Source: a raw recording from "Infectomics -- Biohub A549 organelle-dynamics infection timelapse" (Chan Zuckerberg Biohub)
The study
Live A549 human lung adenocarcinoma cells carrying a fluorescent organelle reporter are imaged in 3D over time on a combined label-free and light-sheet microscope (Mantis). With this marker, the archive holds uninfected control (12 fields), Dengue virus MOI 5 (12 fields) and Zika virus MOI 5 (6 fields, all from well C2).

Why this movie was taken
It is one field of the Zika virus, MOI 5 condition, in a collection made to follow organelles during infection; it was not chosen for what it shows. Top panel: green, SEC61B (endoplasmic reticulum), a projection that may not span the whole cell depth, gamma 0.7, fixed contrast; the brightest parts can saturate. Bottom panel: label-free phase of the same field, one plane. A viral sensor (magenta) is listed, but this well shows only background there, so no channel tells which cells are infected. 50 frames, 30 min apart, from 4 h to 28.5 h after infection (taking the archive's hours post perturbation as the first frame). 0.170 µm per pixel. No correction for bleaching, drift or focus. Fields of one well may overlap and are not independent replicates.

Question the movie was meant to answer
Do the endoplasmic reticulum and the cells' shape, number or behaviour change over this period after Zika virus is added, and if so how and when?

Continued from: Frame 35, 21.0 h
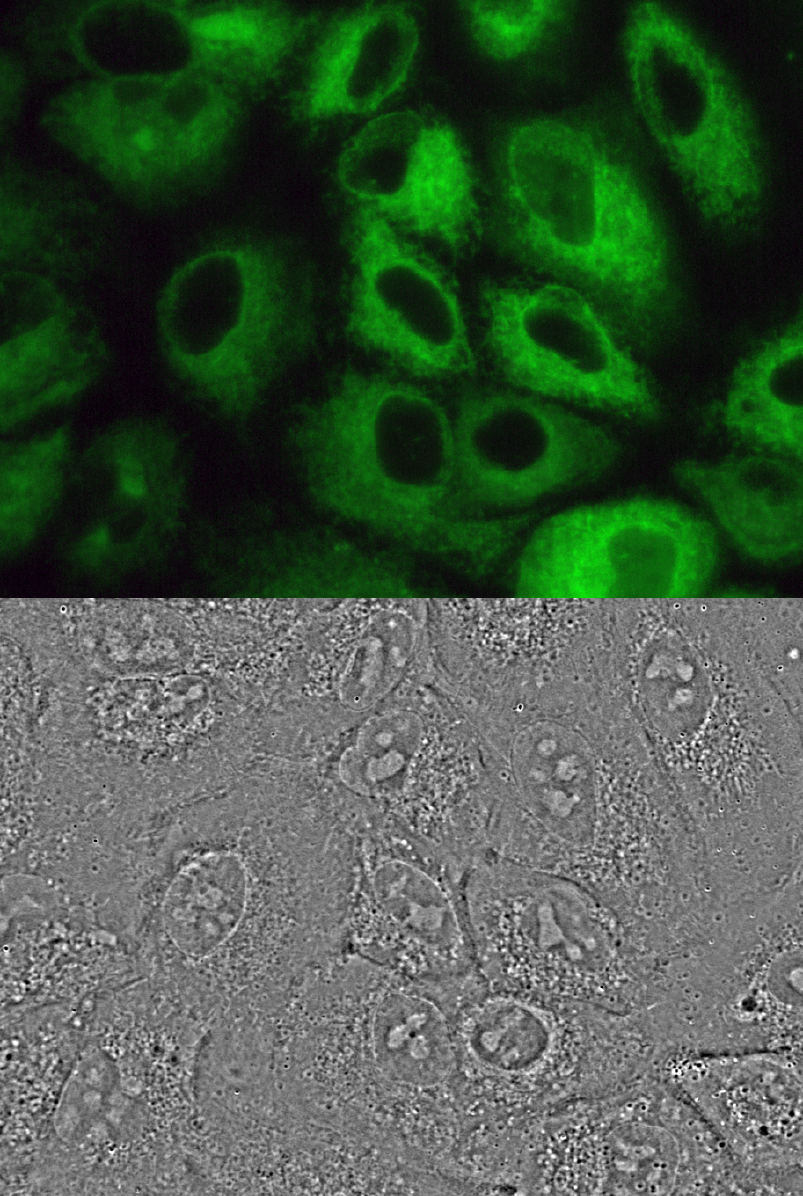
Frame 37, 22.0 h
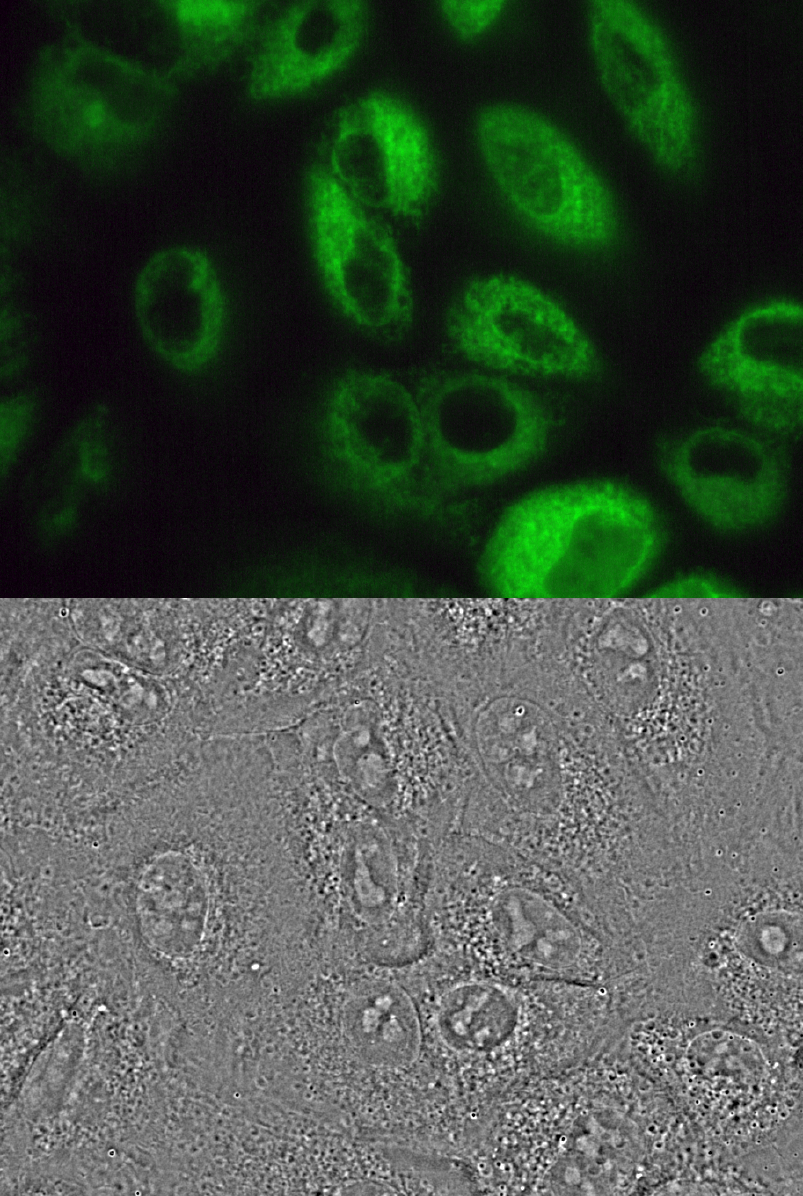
The ER has not collapsed over this hour, although SEC61B seems to retreat from most cell edges. It fades in the flat cells at left and tightens around the nuclei everywhere at once, while phase still shows broad, spread cytoplasm. The imaged plane has probably moved higher in the cells, as at 7 h. The mesh now crossing the nucleus of the right-hand central daughter fits a cut near the nuclear top, so its coarser texture should not be read as viral remodelling.

The compact ER in the dim upper-left cell is different: it stays bright as the surrounding ER fades, so it is a dense body that reaches high in the cell. The two SEC61B-poor areas beside it are no longer distinct, and phase suggests a single nucleus with several nucleoli, so the body was overlying or indenting one nucleus rather than dividing it.

The left-hand central daughter is repolarising: its nucleus has turned more upright and narrowed, and its ER is concentrated toward the newer daughter above, against which it now lies. A new curved phase edge at its opposite end may mark retraction. No cell visibly divides or dies.

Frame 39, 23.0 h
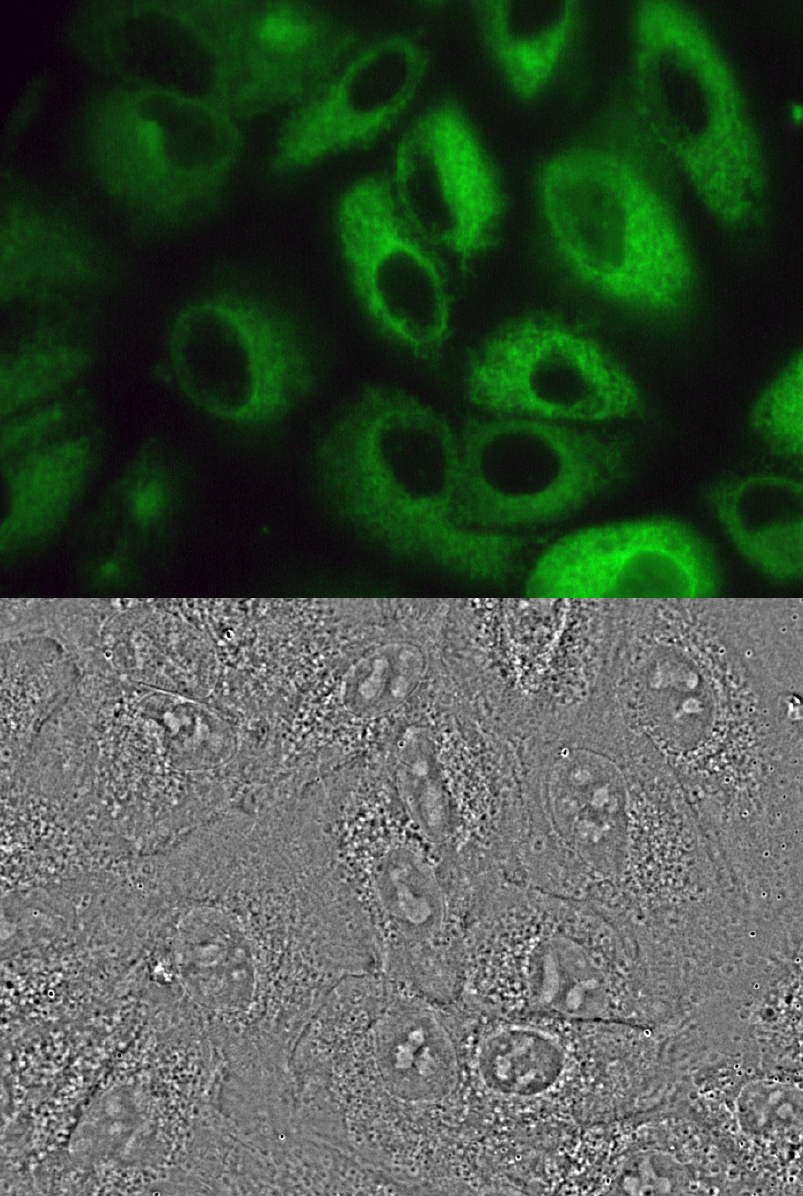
The ER is still spread through these cells, and its return this hour confirms that the apparent retreat at 22 h was focal. At 22.5 h, ER mesh hid several nuclei while phase showed them intact. By 23 h, SEC61B again draws clean nuclear rims and reaches into broad cytoplasm around the isolated left-hand cell and the adjoining pair below. Such simultaneous recovery in many cells is unlikely to be biological regrowth.

The left-hand central daughter has a smooth oval nucleus with ER still gathered toward the newer daughter above, so its polarity has persisted; the curved edge at its opposite end has weakened in phase, leaving retraction unproven. The newer daughter keeps its ER along one side of a narrow nucleus.

At upper left, the compact ER body now presses as a wedge into a single nucleus, and the lower-left cell still carries its two dense patches. Both have outlasted the focus change, as expected of lasting accumulations, viral or centrosomal.

A small SEC61B-positive, phase-bright body at the right edge may be a shed fragment or debris. No cell visibly divides or dies.

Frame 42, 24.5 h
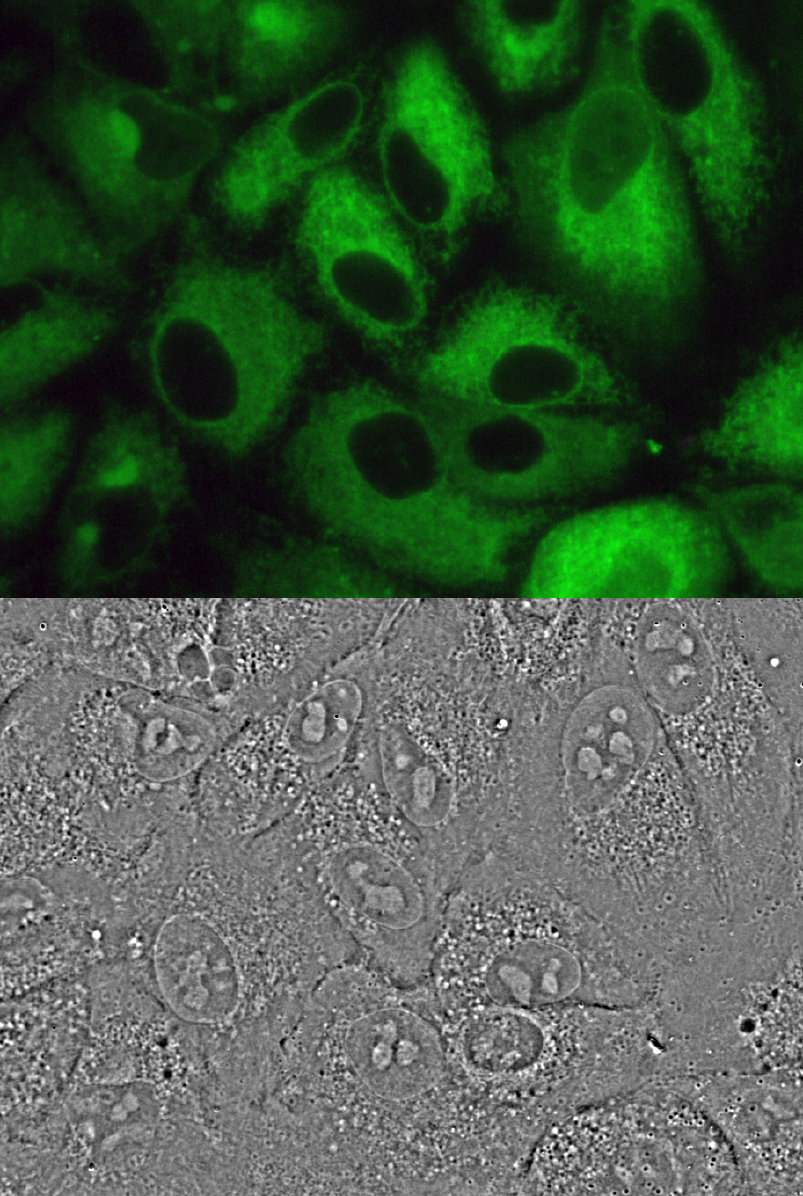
Most cells keep a connected, lacy ER at 24.5 h: as the plane drops from 24 h, SEC61B draws smooth nuclear rims and fine peripheral tubules, so the mesh over several nuclei at 23.5 h was again focal.

The compact ER bodies in the dim left-hand cells are at their clearest. The upper-left one, carried since about 15 h, is a crescent that fills the concavity of a bean-shaped nucleus, about three times brighter than the surrounding cytoplasm and some 20-30 µm² in area. The lower-left one has roughly doubled in brightness since 19 h, with a second patch at the other end of its nucleus. In other work, Zika gathers ER into similar compartments beside bean-shaped nuclei (PMC8699624), so these are strong candidates, although centrosomal packing remains possible.

The tailed daughter, now the large right-hand cell, moved its nucleus toward the upper-right neighbour between 23.5 and 24 h. The ER it has long held on one side now trails behind, so this is a turn of an existing polarity.

At the upper-left cell border, phase shows a cluster of polygonal chambers about 5 µm wide at 24 and 24.5 h. They lack SEC61B and look like the bare ground between cells, so gaps opening between parting cells are as plausible as vacuoles.

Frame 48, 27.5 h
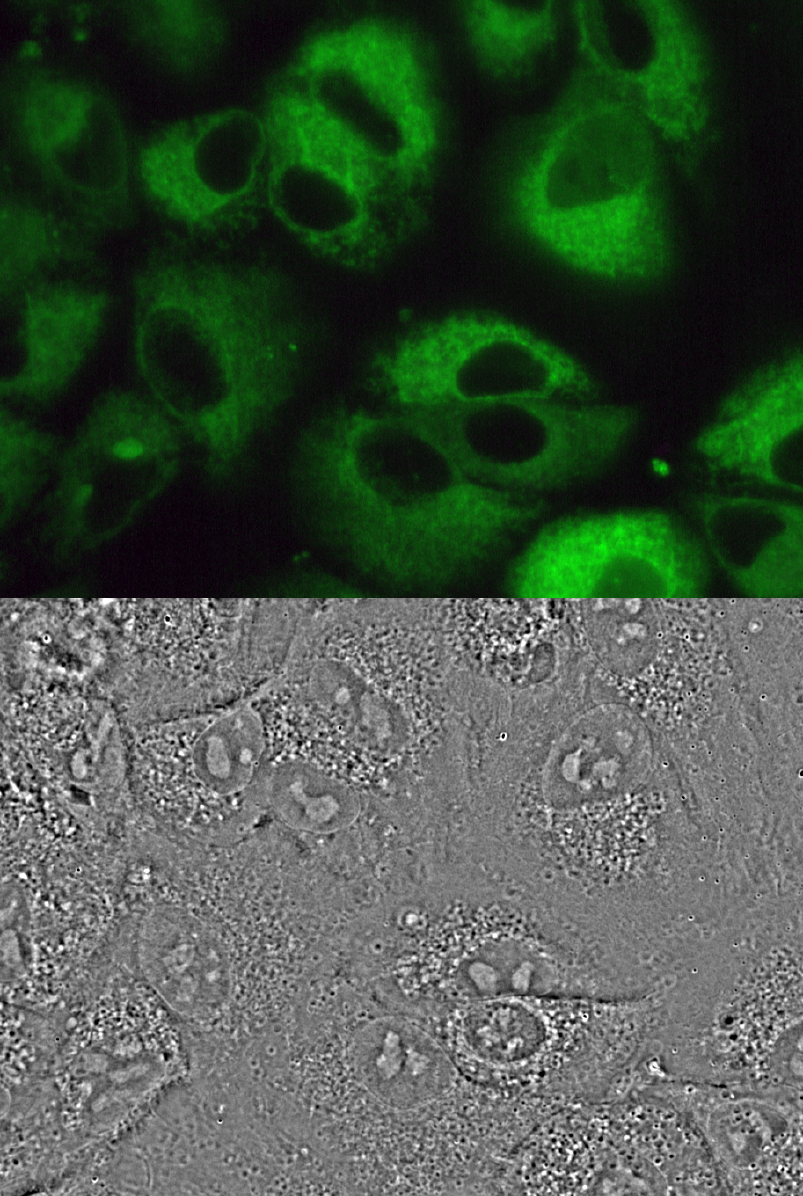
A cell at the upper-left corner has contracted and blebbed and is probably dying, the first good sign of death in this field. It was spread, with a SEC61B-rimmed nucleus, until about 25.5 h; by 26.5 h that ER is gone, and a dense cluster of round, phase-bright protrusions carrying SEC61B takes its place. By 27.5 h the cluster is fading to small SEC61B-positive bodies. Zika may contribute, but background death is possible. The polygonal chambers nearby kept their outlines to about 26 h, then gave way to a widening cell-free gap, which favours spaces between parting cells over ER-derived vacuoles.

The left-hand central daughter has migrated up against the newer daughter above it. Its nucleus turned crosswise by 26 h, and its rear process had withdrawn by 26.5 h. Release of rear adhesion probably let it advance.

The large right-hand cell packs ER and granules into a more compact mass behind its nucleus. At left, the lower-left compact ER body stays bright without further growth, and at 25.5 h it briefly showed a ring-like form. The upper-left body stays dense to 26 h, then becomes broader and more diffuse as that cell changes shape; focus may contribute. Most cells keep reticular ER.

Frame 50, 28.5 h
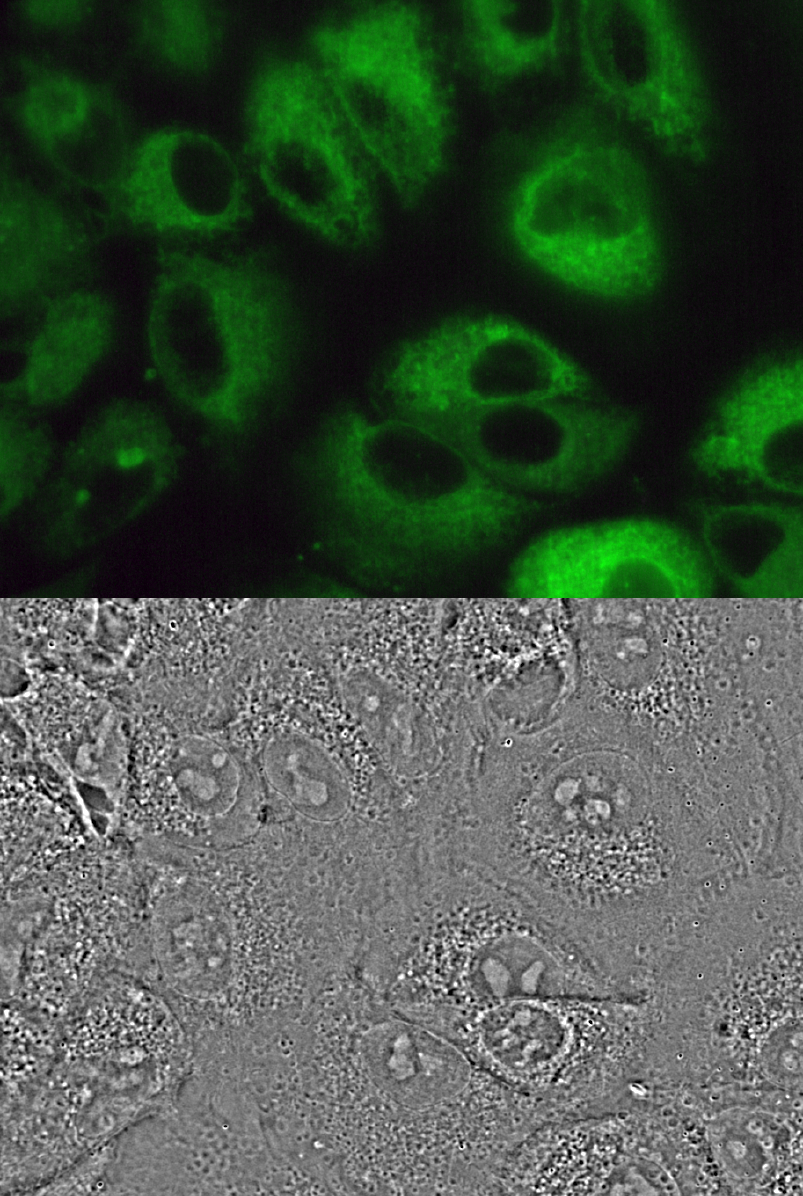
The left-hand central daughter and the newer daughter above it are sliding alongside each other, carrying their ER with them. By 28 h the former's nucleus has swung from crosswise to oblique, and by 28.5 h a thin SEC61B-poor line separates the two cells. ER mesh hides the newer daughter's nucleus, but phase still shows nucleoli.

At upper left, the bleb cluster is gone: a few SEC61B-positive fragments remain at 28 h and none by 28.5 h, and no spread ER returns to that place. The blebbing cell has probably detached or broken up, although its end was not seen directly. Neighbouring cells gain bright, sharp edges and small gaps between them, perhaps by contracting.

The lower-left cell retains its bright, compact ER bodies. The upper-left one is now a broad, faint ring beside the nucleus, a shape that fits a toroidal viral compartment as well as ER arranged around a centrosome. In the right-hand central daughter, above the adjoining pair, ER looks patchier, with a new bright spot, too brief to interpret. Through 28.5 h, migration, division and reversible nuclear deformation dominate in most cells, without field-wide ER collapse, while a few dim cells hold lasting juxtanuclear ER bodies. No infection marker shows whether those cells are the infected ones.

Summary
In these A549 cells, the ER is one continuous membrane joining the nuclear envelope, perinuclear sheets and peripheral tubules, and SEC61B shows it following cell shape. Daughters rounded at 4 h had flattened by 4.5 h. A spindle-shaped cell contracted at 5 h, re-extended, moved its nucleus about 50 µm between 6 and 8.5 h, and divided at the gap between 13 and 13.5 h. Mitotic cells replaced lacy ER with curved layers around a clearing, probably the chromosome and spindle region (7, 15.5 and 18.5 h); daughters with SEC61B-rimmed nuclei followed by 8, 16 and 20 h. Another cell probably divided at the right edge around 19.5–20.5 h. From about 15 h, compact ER bodies appeared beside the nuclei of a few dim left-hand cells and lasted for hours. Apparent ER retreats at 7, 16.5–17 and 21.5–23.5 h were focal. A cell at upper left blebbed at 26.5 h and had vanished by 28.5 h, probably dead.

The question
Partly answered. In most cells, ER and shape change through migration, division and respreading, with no field-wide ER collapse. The one lasting ER change is local: a ring beside a bean-shaped nucleus at upper left by 15 h, dense to 26 h and ring-like again at 28.5 h, a lower-left body from about 18.5 h that doubled in brightness by 24.5 h, and a band in a third cell from 18.5 h. Form and timing match Zika compartments in other cells (PMC8699624, PMC13288479). Dense ER bodies also occur in two other Zika fields, whereas three uninfected fields show one-sided ER and cleft nuclei but no comparable lasting bodies. This favours infection in these few cells, but without a marker it is not proof. No division was seen after about 20.5 h; uninfected fields still show rounded or dividing cells then, but so few cells are followed that this could be chance. Drift and edge crossings prevent reliable counts. SEC61B dimming and growing granularity also occur in uninfected fields, so neither is specific.

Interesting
1. Compact ER bodies form within a few cells only. One lies in the upper daughter of the 4 h division, while its sister keeps only the broad one-sided ER it had since 4.5 h. They are probably viral replication compartments, though centrosomal packing or reporter stacking is possible; confidence is moderate. Stain the same cells for dsRNA, Zika NS proteins and pericentrin, and score many uninfected cells blind.

2. Daughter nuclei repeatedly form with ER-filled clefts that smooth within hours, whereas the notch holding the upper-left body lasted. The ER and centrosome may indent a soft new envelope. The pattern is fairly secure, the cause is not. Uninfected nuclei are also cleft, so label DNA, lamin and centrosomes there and perturb microtubules.

3. Granules and ER gather on the same side of the nucleus, clearly in the large right-hand cell at 28.5 h. They may be lysosomes, lipid droplets or other vesicles drawn to a shared microtubule-organizing region. Granules also increase without virus, so culture age may explain them. Add LysoTracker and lipid dyes, then depolymerize microtubules.

